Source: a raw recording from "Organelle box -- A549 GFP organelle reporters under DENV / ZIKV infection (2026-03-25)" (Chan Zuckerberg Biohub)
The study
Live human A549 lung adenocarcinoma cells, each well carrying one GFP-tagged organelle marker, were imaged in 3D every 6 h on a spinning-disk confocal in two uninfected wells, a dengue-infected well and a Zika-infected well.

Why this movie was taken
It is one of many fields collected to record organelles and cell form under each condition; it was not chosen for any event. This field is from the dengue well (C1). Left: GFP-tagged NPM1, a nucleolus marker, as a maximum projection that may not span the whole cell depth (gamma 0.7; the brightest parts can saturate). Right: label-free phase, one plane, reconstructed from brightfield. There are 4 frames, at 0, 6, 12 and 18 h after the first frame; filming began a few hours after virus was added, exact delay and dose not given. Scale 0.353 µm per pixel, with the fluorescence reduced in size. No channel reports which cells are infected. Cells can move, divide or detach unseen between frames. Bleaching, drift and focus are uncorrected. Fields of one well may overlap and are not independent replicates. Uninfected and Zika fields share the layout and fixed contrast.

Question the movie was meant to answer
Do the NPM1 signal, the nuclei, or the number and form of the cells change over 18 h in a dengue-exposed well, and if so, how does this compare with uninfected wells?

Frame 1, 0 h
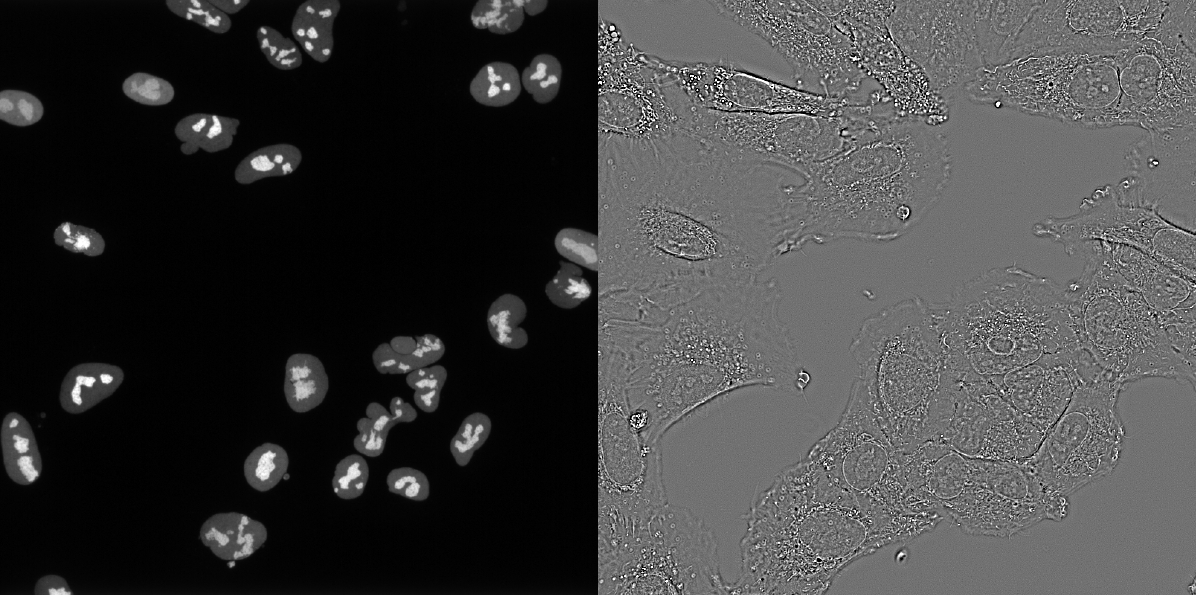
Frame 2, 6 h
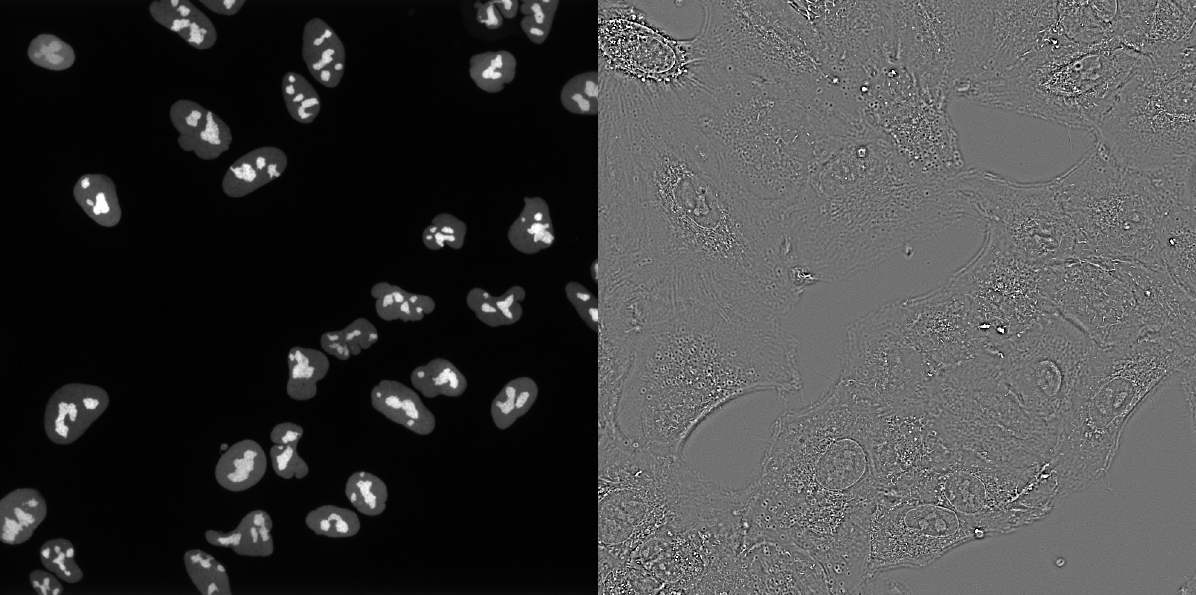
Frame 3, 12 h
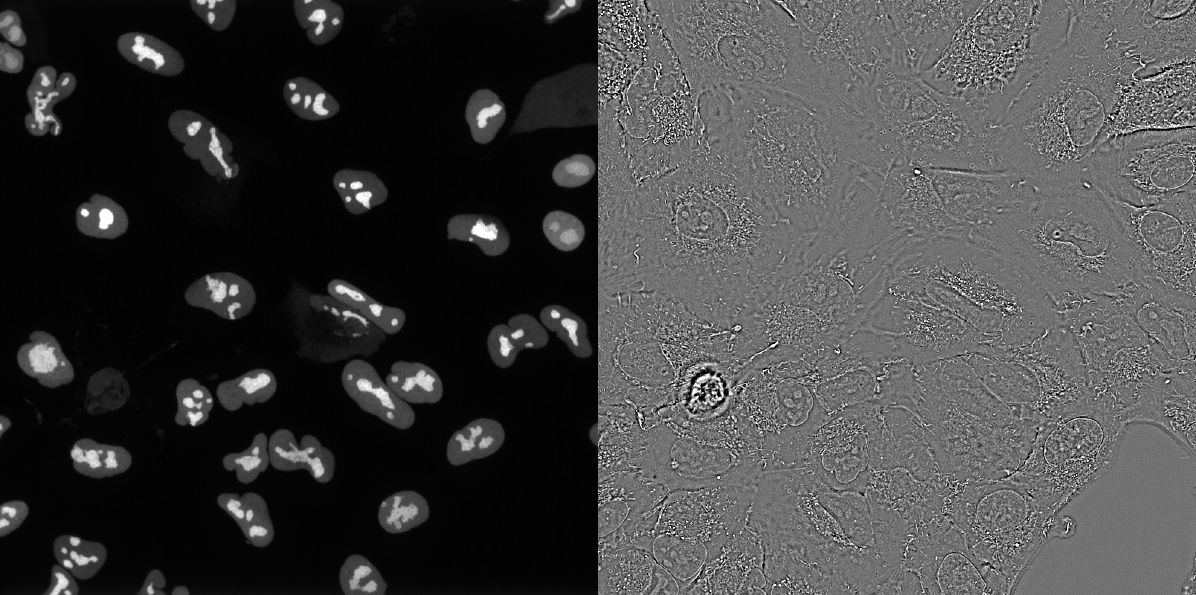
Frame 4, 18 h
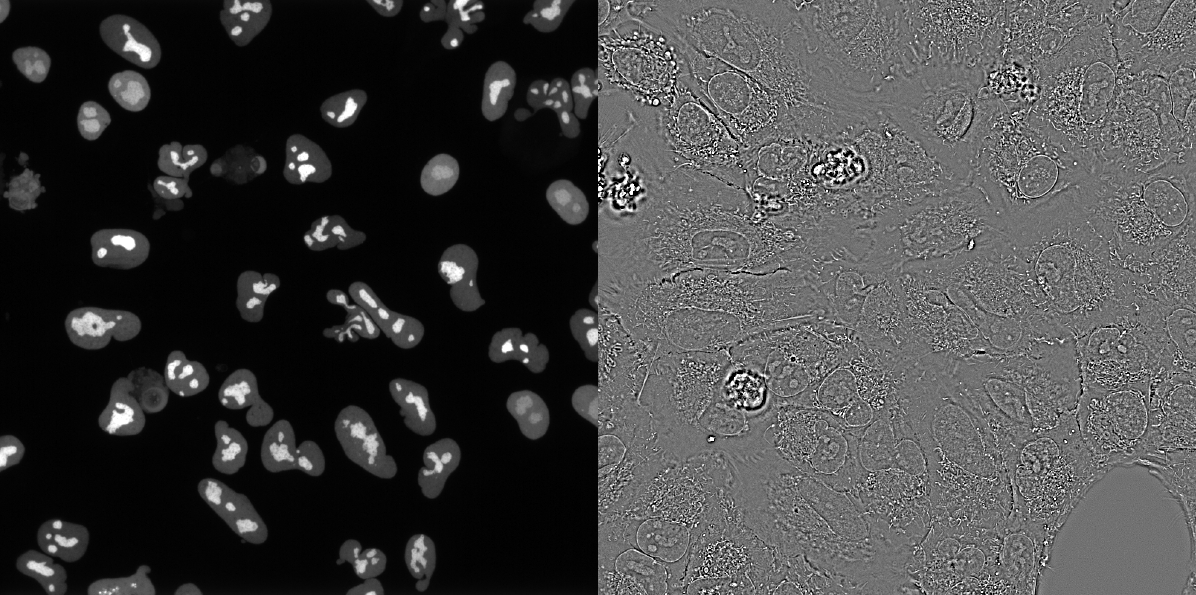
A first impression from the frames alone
Smooth oval nuclei with a shifted NPM1 balance form a distinct-looking class, often close together. These nuclei have brighter nucleoplasm and dimmer nucleoli than neighbours, and most are smooth ovals in a field where lobed nuclei are common. At 12 and 18 h several lie near one another. The earlier measurements suggest a change in partition, since expression level alone would not raise one pool and lower the other. NPM1 partition depends on rRNA, phosphorylation and oligomer state. Linking low partition with smooth nuclear shape is new here: recent daughters, a subclone, a taller cell shape or nucleolar stress could each give both. Uninfected wells contain such nuclei, so dengue is not required.

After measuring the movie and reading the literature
A separate nucleus type: weak nucleolar NPM1, smooth outline
In five of six fields, 43 of 405 nucleus views of these human lung cancer cells, from infected and uninfected wells, show the nucleolar protein NPM1 in a sharply different balance (nucleoli about twice as bright as the rest of the nucleus, not almost five times), and these nuclei are smoother and sit in cells that look grainier in a separate label-free image.

The tests that would settle the cause cannot be run on these movies: staining untagged NPM1, 3D nuclear height, lineage through division and the sequence of the tagged locus. What can be settled is whether the class exists.

It does. NPM1 is a nucleolar protein, and its share in the nucleoplasm is often read as stress. In 43 of 405 cleaned nucleus-views, from five of six fields, the nucleolus is about 1.8 times as bright as the nucleoplasm; in the other 362 it is about 4.8 times. Between 2.2 and 2.9 there is almost nothing once early-G1, mitotic, dying and merged objects are removed by eye, and the two peaks are present before that cleaning. Mean nuclear signal is equal, but nuclei are smaller and total projected signal is 17% lower, so the claim is altered balance rather than identical amount.

The shape claim holds: 95% of low nuclei are smooth against 54% of high ones, and 16 of 18 field-frames agree; uninfected2_4 is the exception. The proximity claim is weak (12 of 40, 5.4 expected).

One measurement adds something. The cytoplasm around low nuclei is grainier in the label-free channel, in five of five movies that have them (AUC 0.77-0.91). A class defined by GFP thus differs in a channel that does not see GFP. Could the projection create all this? A taller or blurred nucleus could add light to the nucleoplasm, and low nuclei do dim more at the rim. But 21 equally grainy high views keep ratios of 3.0 or more. Projection is unlikely as the whole cause, not excluded. Saturation acts against the finding.

Two of three uninfected fields contain the class, so dengue is not required. None of 83 short links crossed between classes, but only five, from four objects, started low. By eye one nucleus and one touching pair stay low for 18 h. One possible division gives two low nuclei, or is a binucleate cell. Two newborn pairs seem to become high within 6 h; a third may not.

A stable subclone of the reporter line is the best reading (about 50%), a long-lived physiological state the main rival (about 33%); both are inferences. The dull version is an altered NPM1-GFP allele, and the record gives neither construct nor clonality. The nearest opened paper, PMC5133708, shows induced, graded release of NPM1 under stress. Ten searches found no discrete class without added stressor that also has smooth nuclei and grainier cells; that is what remains new, for this one line and these six fields.

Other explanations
(1) Long-lived physiological state with no genetic difference (nucleolar stress, quiescence, p53, cell-cycle stage): about 33%. For: NPM1 enters the nucleoplasm under stress (PMC5133708); grainier cells; lower nucleolar phase contrast; smaller nuclei. Against: discrete, nucleolar area fraction unchanged (0.30/0.29), 0 of 83 links switch. (2) Geometry, focus or taller cells as the cause of the low ratio: about 8%. For: steeper rim fall-off, smaller area, grainier phase, and within the high class ratio falls slightly with texture (rho -0.28). Against: 21 high views with equally grainy surroundings keep ratios 3.0-5.3, median 4.5, and solidity 0.93; at equal texture low nuclei are still smoother (mean percentile 0.82, n=33). Needs 3D data, not available. (3) Recent daughters: about 5%. Early-G1 nuclei look speckled with cytoplasmic signal; two pairs in uninfected1_1 are followed at the same place by high lobed nuclei, but a pair in uninfected2_4 has a low nucleus nearby 6 h later (eye linkage), which goes the other way. (4) Dengue effect: about 3%. Main-field low count rises from 1 to 6 at 18 h; uninfected2_4 also rises (0 to 4), uninfected1_1 falls (3 to 1). (5) Saturation, gamma or bleaching: about 1%; both classes lie side by side in one frame.

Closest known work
Nearest: PMC5133708 (opened, passages): stress moves EGFP-NPM1 from nucleolus to nucleoplasm; same direction, but induced, dose-dependent and over minutes. Left as new: a discrete minority without added stressor, with smoother nuclei and grainier cells. PMC13663732 (opened, passages): tyrosine-phosphorylated NPM1 is mainly nucleoplasmic; genotoxic stress releases NPM1; no discrete class in the passages read. PMC5838202 (opened, passages): nucleoplasmic and nucleolar NPM1 oligomer pools and C-terminal variants, bulk biochemistry. PMC11098740 (opened, passages): clones in a tagged pool are recognised by localisation pattern; shows the principle only. Abstracts only: PMC3902904, NPM1 variant lacking the basic region is retained less in nucleoli; PMC3595268, UV moves fluorescent NPM to the nucleoplasm.

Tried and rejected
Graded relation of ratio and solidity: absent in each of six movies (rho -0.18 to 0.11) and within the high class (rho 0.04), so the link is between classes only. Texture as hidden cause: small graded effect within high cells (rho -0.28), not enough to reach the low peak. Phase texture inside the nucleus: weaker (AUC 0.69). Nucleoplasmic signal variation (0.11/0.38) not relied on, since nucleolar edges spill into it. Automatic drift correction gave implausible shifts for three frame pairs (main 3-4, ZIKV 3-4, uninfected2_4 1-2), so links there are lost or unreliable. An earlier draft explained the rise at 18 h in the main field by stage displacement; that rested on one of those failed shifts and is withdrawn.

